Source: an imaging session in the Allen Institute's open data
# A patch of motor cortex quietens when the water comes, while its conditioned neuron barely has to work

One neuron in a mouse's motor cortex was linked to a water spout, and it earned water on 255 of 262 trials. That looks like mastery, but for most of the session a silent cell would have scored as well. The threshold lay so close to the neuron's resting brightness that measurement noise alone could bring the spout in.

The cortex around it was nevertheless engaged. A signal shared by nearly every recorded cell rose when the spout was pulled away and peaked as the tongue reached for it. A third of a second after water it had fallen halfway, just as the tongue was working fastest. For 150 trials the conditioned neuron's well-timed activity could be explained by this common rise. Only later, when fading fluorescence had made the task harder by accident, did it appear to gain a response of its own, and that response did not last.

## The circuit and the task

The upper layers of primary motor cortex combine input from sensory cortex, frontal cortex and thalamus, and excite the deeper neurons that send commands to the brainstem and spinal cord. A brain–computer interface asks whether this network can learn to drive one arbitrarily chosen member. In the published version of this task it can: the chosen neuron's response roughly doubles within 40 trials, while most neighbours change little (Daie and colleagues, 2026, preprint, PMC12991118).

Here, 19 hand-picked cells were imaged 125 µm below the surface, near the top of layer 2/3, about 19 times a second for 46 minutes. The head-fixed mouse, a four-month-old female, carried the red calcium indicator jRGECO1a, which in these transgenic lines mainly labels pyramidal neurons (Dana and colleagues, 2018, PMC6181368). She was also engineered to give access to noradrenaline neurons and had received a virus near them. The signals are taken to be cortical, although the colour recorded is not documented and labelled axons could contribute. Her training history is unknown. She licked ahead of the water on 92% of the first 50 trials, so she probably knew the routine.

Each trial began with the spout withdrawing, followed 0.18 s later by a tone. Whenever the conditioned neuron was brighter than a fixed threshold, the spout stepped back towards the mouth, faster for brighter signals. Nine steps within 10 s, followed by a lick, released water. After two seconds for drinking, the neuron had to stay quiet for half a second, and the next trial started 1.3 s later.

Activity is given as a percentage above each cell's slowly changing resting brightness. Changes are in percentage points, with standard errors. Each cell's signal includes light from the surrounding mesh of axons and dendrites, the neuropil. All measurements come from this one session.

## The conditioned neuron

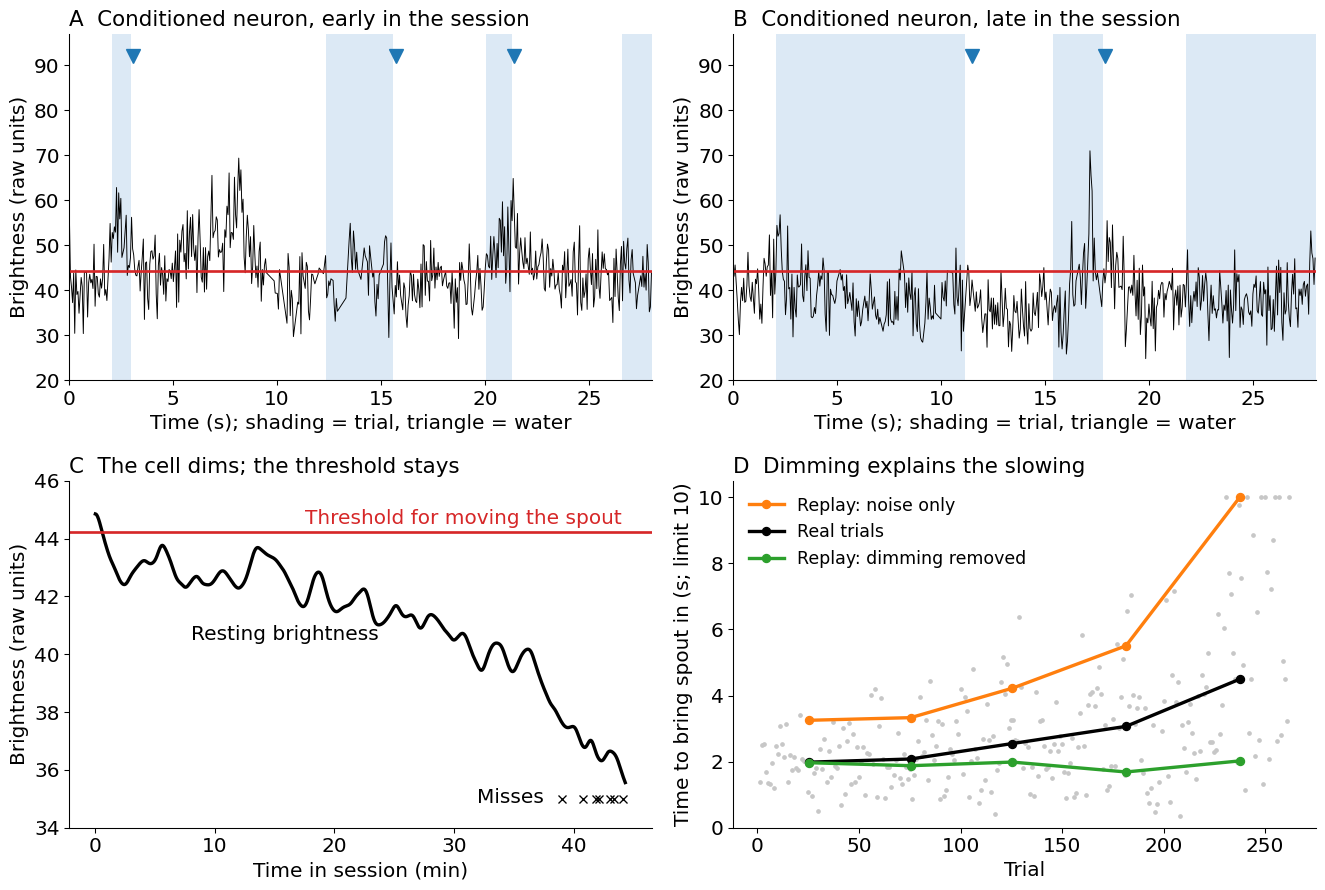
### 1. Noise was enough for the early trials, and fading lost the late ones

During the first 50 trials the threshold lay 3% above the neuron's resting brightness, while frame-to-frame noise was about 11%. The cell was therefore above threshold in half of all frames (panel A). Upward flickers moved the spout forward and downward flickers never moved it back, so noise acted as a ratchet.

Replaying the neuron's trace through the spout's rule reproduces the real trial durations (correlation 0.93) and the same seven misses. A simulated silent cell, with the same resting brightness and noise, succeeds on more than 99% of the first 212 trials. It is only slower, needing about 3.3 s early in the session where the real cell needed 2.0 s. Given the signal shared by its neighbours as well, it needs just 2.1 s.

The neuron then faded by 13%, leaving the threshold 18% above rest in the last 50 trials (panels B and C). All 19 cells faded, by 6–18%. The fading gathered pace after 20 minutes, unlike simple bleaching, so optical drift or falling background activity may have contributed. The median trial lengthened from 2.0 to 4.5 s, and every miss fell in the last 32 trials. With the fading removed, replayed trials stay near 2 s and none fails (panel D).

In those last 50 trials noise no longer sufficed: the silent cell succeeds on 30%, against 86% for the real one. Even then the neuron's own firing supplied only part of the difference, since adding the shared signal lifts the silent cell to about 65%.

Fading also imitated improvement. Rewards rose from 4.9 per minute in the first 50 trials to 7.0 in trials 151–212, because a dimmer cell satisfied the between-trial quiet rule sooner. That wait shrank from 4.8 to 1.3 s, and it does not shrink when the fading is removed.

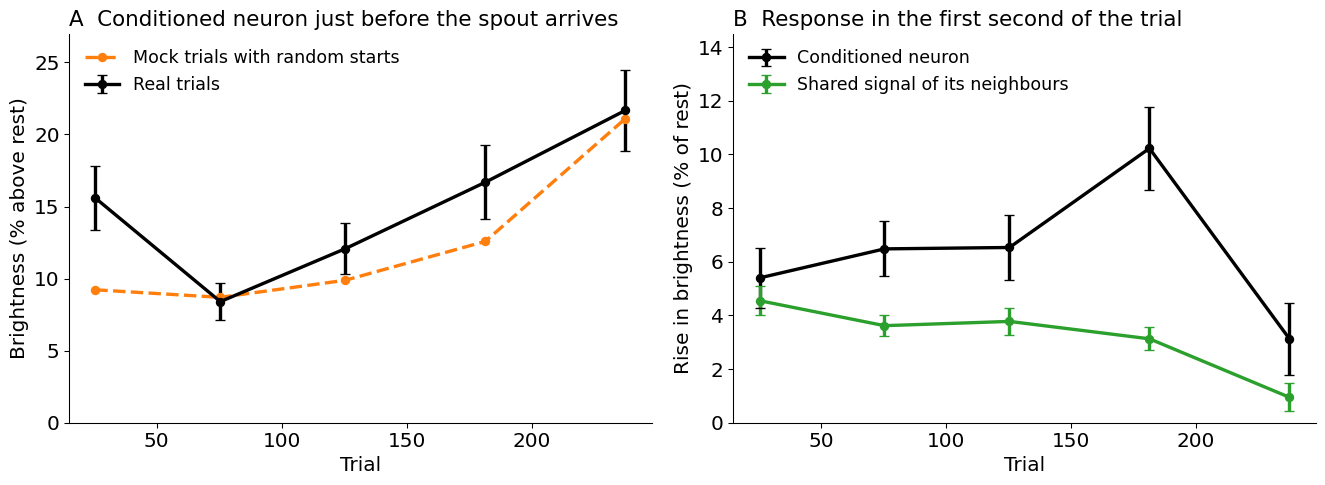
### 2. The neuron first followed its neighbours, then briefly stood out

The conditioned neuron was far from silent. It produced 168 large calcium events during the task, presumably bursts of spikes, or 3.8 per minute. They typically reached 46% above rest, lasted about 0.4 s, and came more often during trials than between them (5.7 against 3.0 per minute). Yet only 31% of rewarded trials contained one, rising from 26% in the first 50 trials to 58% in the much longer last 50.

Its brightness just before the spout arrived grew from 8% in trials 51–100 to 22% at the end, which resembles learning. However, mock trials started at random moments in the same trace grow almost identically, from 9% to 21% (panel A). As the threshold became harder to reach, only larger events could finish a trial. The first 50 trials did exceed the mock ones, 16% against 9%, but most of that excess was shared with the neighbours. Nor was there rapid early learning: trial duration did not fall over those 50 trials.

The cell's activity was still usefully timed. Over the first 150 trials, real starts brought the spout in 14% sooner than random starts. That advantage vanished once the signal shared with its neighbours was subtracted.

Trials 151–212 were different. The neuron's response in the first second of the trial reached 10.2 ± 1.6 points, up from 5.9 ± 0.8 in the first 100 trials (panel B). It burst soon after the start on 26% of these trials, against 10% of earlier ones. No other cell gained more than 0.6 points. Real starts were now 24% faster than random ones, and still 19% faster without the shared signal. The stretch was picked after the fact, and the evidence is only suggestive: shuffled trial orders match the session's best stretch in roughly 1–10% of cases, depending on how the response is measured.

One guess is that reward began to strengthen this cell's inputs only once it depended appreciably on the cell's firing. Against that, the response fell to 3.1 points in the last 50 trials, when it was most needed, and it showed no trend across the whole session. A passing change in posture or movement would fit equally well.

## The surrounding network

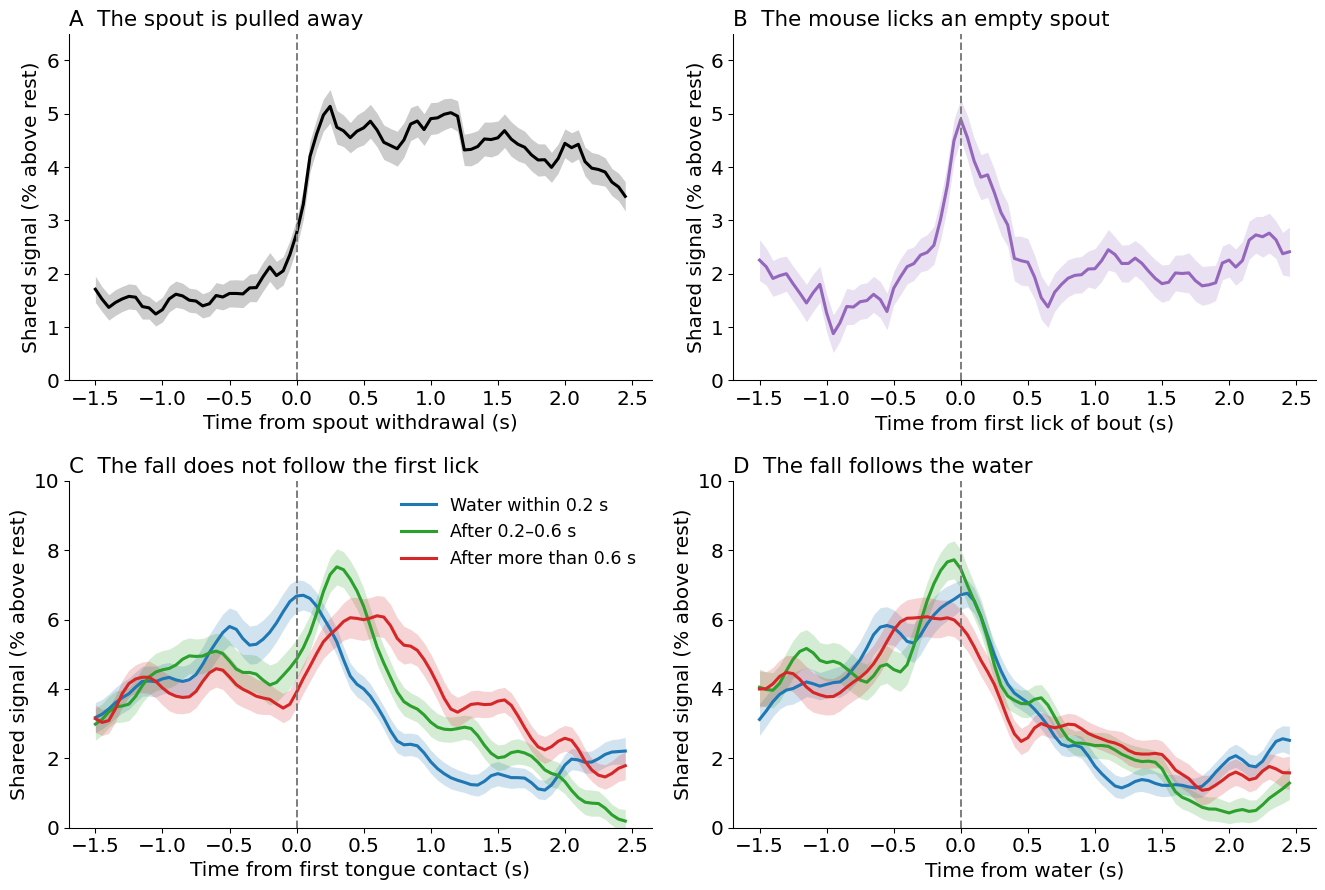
### 3. The whole patch brightens when the spout leaves

All pairs of cells were positively correlated, with a median of 0.26. One common pattern carried 32% of the variance and the next only 6%. Just five cells had frequent large events of their own. The "shared signal" in the figures is the average of 15 cells, leaving out the conditioned neuron and three other strongly active ones. It probably reflects neuropil at least as much as the cell bodies, so cells that brighten together need not all be firing.

At trial start, 18 of the 19 cells brightened more than expected from randomly shifted timing. The shared signal rose by 3.2 ± 0.2 points (panel A). It was halfway to its peak roughly 0.1 s after the spout began to withdraw, just before the tone, although timing is uncertain by a frame or two. The withdrawal, heard or felt, is thus the likelier trigger. About a sixth of the rise came earlier still, perhaps as anticipation or as a rebound from the enforced quiet period.

The average trial suggests a plateau, but long trials reveal two peaks. On the 71 rewarded trials in which the tongue took more than 3 s to meet the spout, the signal rose by 2.0 points, sagged to 1.0 during the wait, and climbed to 3.6 as licking began and water came. Part of the sag is expected, because a dim patch itself makes a trial long.

Brain movement explains only part of the rise at trial start. The tissue shifted by about 0.4 µm sideways over an average trial, and measured movement predicted 11% of the shared signal's variance. Allowing for it left 2.5 of the 3.2 points. Movement was sampled only once a second, however, so brief jolts could have been missed.

Movement-related activity is known to be widespread in the mouse brain and strongest in motor regions (Wang and colleagues, 2025, PMC12779545). The likely source here is a broad input accompanying the animal's orienting and readiness to lick. Arousal and body movement cannot be separated in this recording.

### 4. The shared signal falls with the water, while licking continues

The shared signal stood at 6.5% when water was delivered. One to two seconds later it was back at its pre-trial level of 1.5%, and 18 of the 19 cells had fallen. It did not simply follow the lick rate. Half of the fall came while licking was fastest, at 6.3 contacts per second in the half second after water, up from 4.7 in the half second before. Licks that missed the spout went unrecorded, so they may still contribute during the approach.

The trials supply a natural test. The mouse often touched the spout before it had completed its journey, and then had to keep licking until water came. Water followed the first touch within 0.2 s on 108 trials, after 0.2–0.6 s on 69, and later still on 78. Measured from the first touch, the shared signal had fallen halfway after 0.44, 0.68 and 1.08 s in these three groups (panel C). Measured from water, the times were nearly the same: 0.34, 0.26 and 0.28 s (panel D).

Some fall is expected simply because trials end when the conditioned neuron, and with it the neighbourhood, happens to be bright. Mock trials show that this yields about 1.4 of the 5 points. Allowing separately for brain movement leaves a fall of 3–4 points.

Licks that the mouse began by herself tell a similar story. She made 131 bouts of at least three licks at the empty spout between trials, with no cue. At least 13 of the 19 cells brightened at bout onset, and the shared signal rose by 2.6 ± 0.3 points, beginning just before contact (panel B). Within about half a second most of the rise had gone, although licking continued at three to four per second. Self-started licking and the start of a trial therefore both recruited a broad signal. The cells most driven by one were only loosely those most driven by the other (correlation 0.2, or 0.5 without the drinking cell described below).

This patch of cortex seems concerned with starting an action and pursuing its goal, more than with rhythmic drinking. A plausible mechanism is that cortical drive is withdrawn once brainstem circuits, which are known to generate the lick rhythm, can carry on alone. Water came only about 0.1 s after the spout reached its goal, so either event could be the stop signal.

## Cells that go their own way

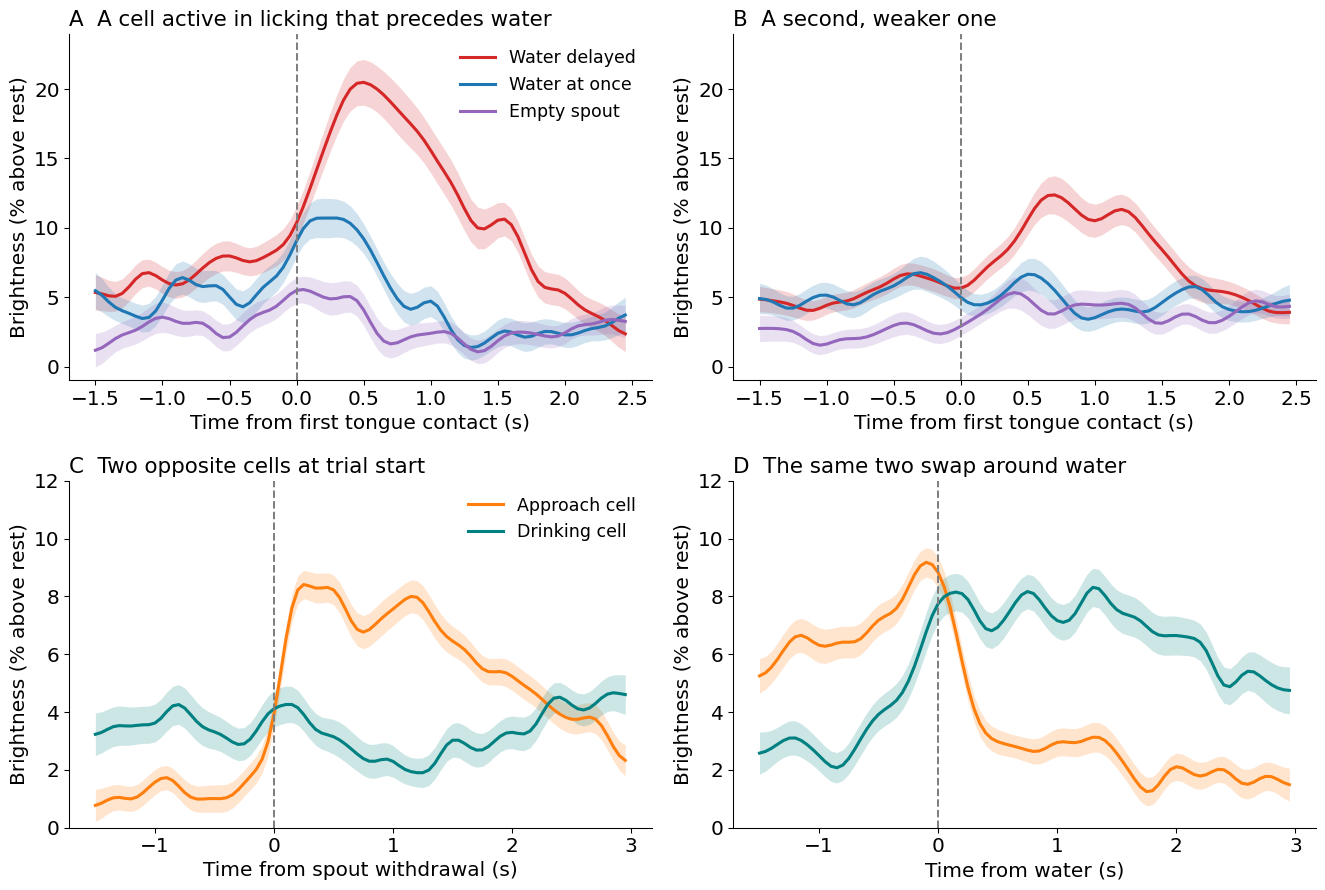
### 5. Two cells prefer licking that has not yet paid off

Aligned to water, one cell looks like a reward neuron: in the following half second it stood 10 points above its earlier level, the largest rise of any cell. Its dependence on the wait says otherwise (panel A). In the second after first tongue contact, it rose by 11.9 ± 1.4 points when water was delayed by at least 0.2 s. It rose by only 2.2 ± 1.1 when water came at once, and by 0.3 ± 1.1 during licking at the empty spout between trials. Neither water nor licking was sufficient to drive it strongly.

A second cell showed a weaker version (panel B), rising by 5.5 points with delayed water, not at all with immediate water, and by 2.5 at the empty spout. Both cells kept their preference in each half of the session and after subtraction of the shared signal. Delayed trials were commoner early in the session and moved the brain more. Allowing for both, and for the conditioned neuron's activity, left differences of about 5 points each. The remaining evidence is modest (p = 0.03 and 0.02), particularly as these cells were singled out after inspection.

On delayed trials the tongue typically first met the spout two steps short of its goal, about 1.4 mm farther away. These cells may therefore take part in long, effortful tongue reaches, or in the posture that supports them. They could instead signal that water is expected and has not come. Motor cortex is known to carry cue and reward responses (Lee and colleagues, 2022, PMC8856656), but in this task reach and expectation change together.

### 6. One cell is quietest during the approach and stays on through drinking

Two other cells divided the trial between them (panels C and D). An "approach cell" rose by 6.5 points when the spout withdrew, twice as much as the shared signal. It fell from 9.1% at water to 2.8% within the next second. It also gave the largest response at the onset of self-started licking, 6.3 points, so it is not simply a detector of the moving spout.

A "drinking cell" did the reverse. It was the only one of the 19 that failed to brighten at trial start. It rose in the half second before water, and then it alone held its level for about two seconds while the rest fell. It averaged 2.1% during the approach, 4.0% during lick-free pauses between trials and 7.5% during drinking. The contrast between drinking and approach held in both halves of the session. Because its rise preceded the water, and it also brightened at the start of unrewarded licking, mouth movement or posture is a likelier cause than taste.

This is the best candidate for a suppressed cell, since it dipped by about 2 points a second into the approach, while the surrounding tissue was bright. Local inhibition could produce that, but so could activity dying away from the previous drink. In pauses more than 4 s after water, the cell was not reliably brighter than during the approach.

## When engagement fades

### 7. The response at trial start wanes, but the conditioned neuron keeps bursting

The shared response at trial start fell from 4.5 points in the first 50 trials to 0.9 in the last 50. The peak at water held up better, falling from 6.6 to 3.5 points above the pre-trial level. The mouse's eagerness declined alongside them. She touched the spout early on 42% of late rewarded trials, down from 92%, and her licking between trials dropped tenfold. Late spouts also moved less in the first second and so provided less stimulation, but about two thirds of the decline at trial start remained after allowing for this. Satiety is the obvious guess, though it cannot be separated from fatigue or elapsed time.

Imaging continued for 83 s after the task stopped. In that interval the shared signal fluctuated less than in any of 32 equally long stretches of the task. The median correlation between cells fell to 0.14, below the task's range of 0.19–0.38. The conditioned neuron nevertheless burst six times, or 4.4 per minute, close to its rate during the task.

The interval is short and behaviour was not logged. It suggests that about half of the correlation between these cells came with the animal's engagement, while the conditioned neuron could burst with neither cue nor reward.

## What the session adds up to

This patch of upper motor cortex carried two kinds of activity. A small, widespread signal rose when the spout was lost, peaked as the tongue reached for it, and fell with the water. On top of it, a few cells were most active during approaching, reaching or drinking, and the conditioned neuron fired bursts that were only loosely tied to the trials.

The interface could not tell these sources from each other, or from noise. For most of the session, reward therefore gave the circuit little information about which neuron mattered. That may be why the rapid, selective learning reported in other sessions is missing here, despite a 97% success rate.

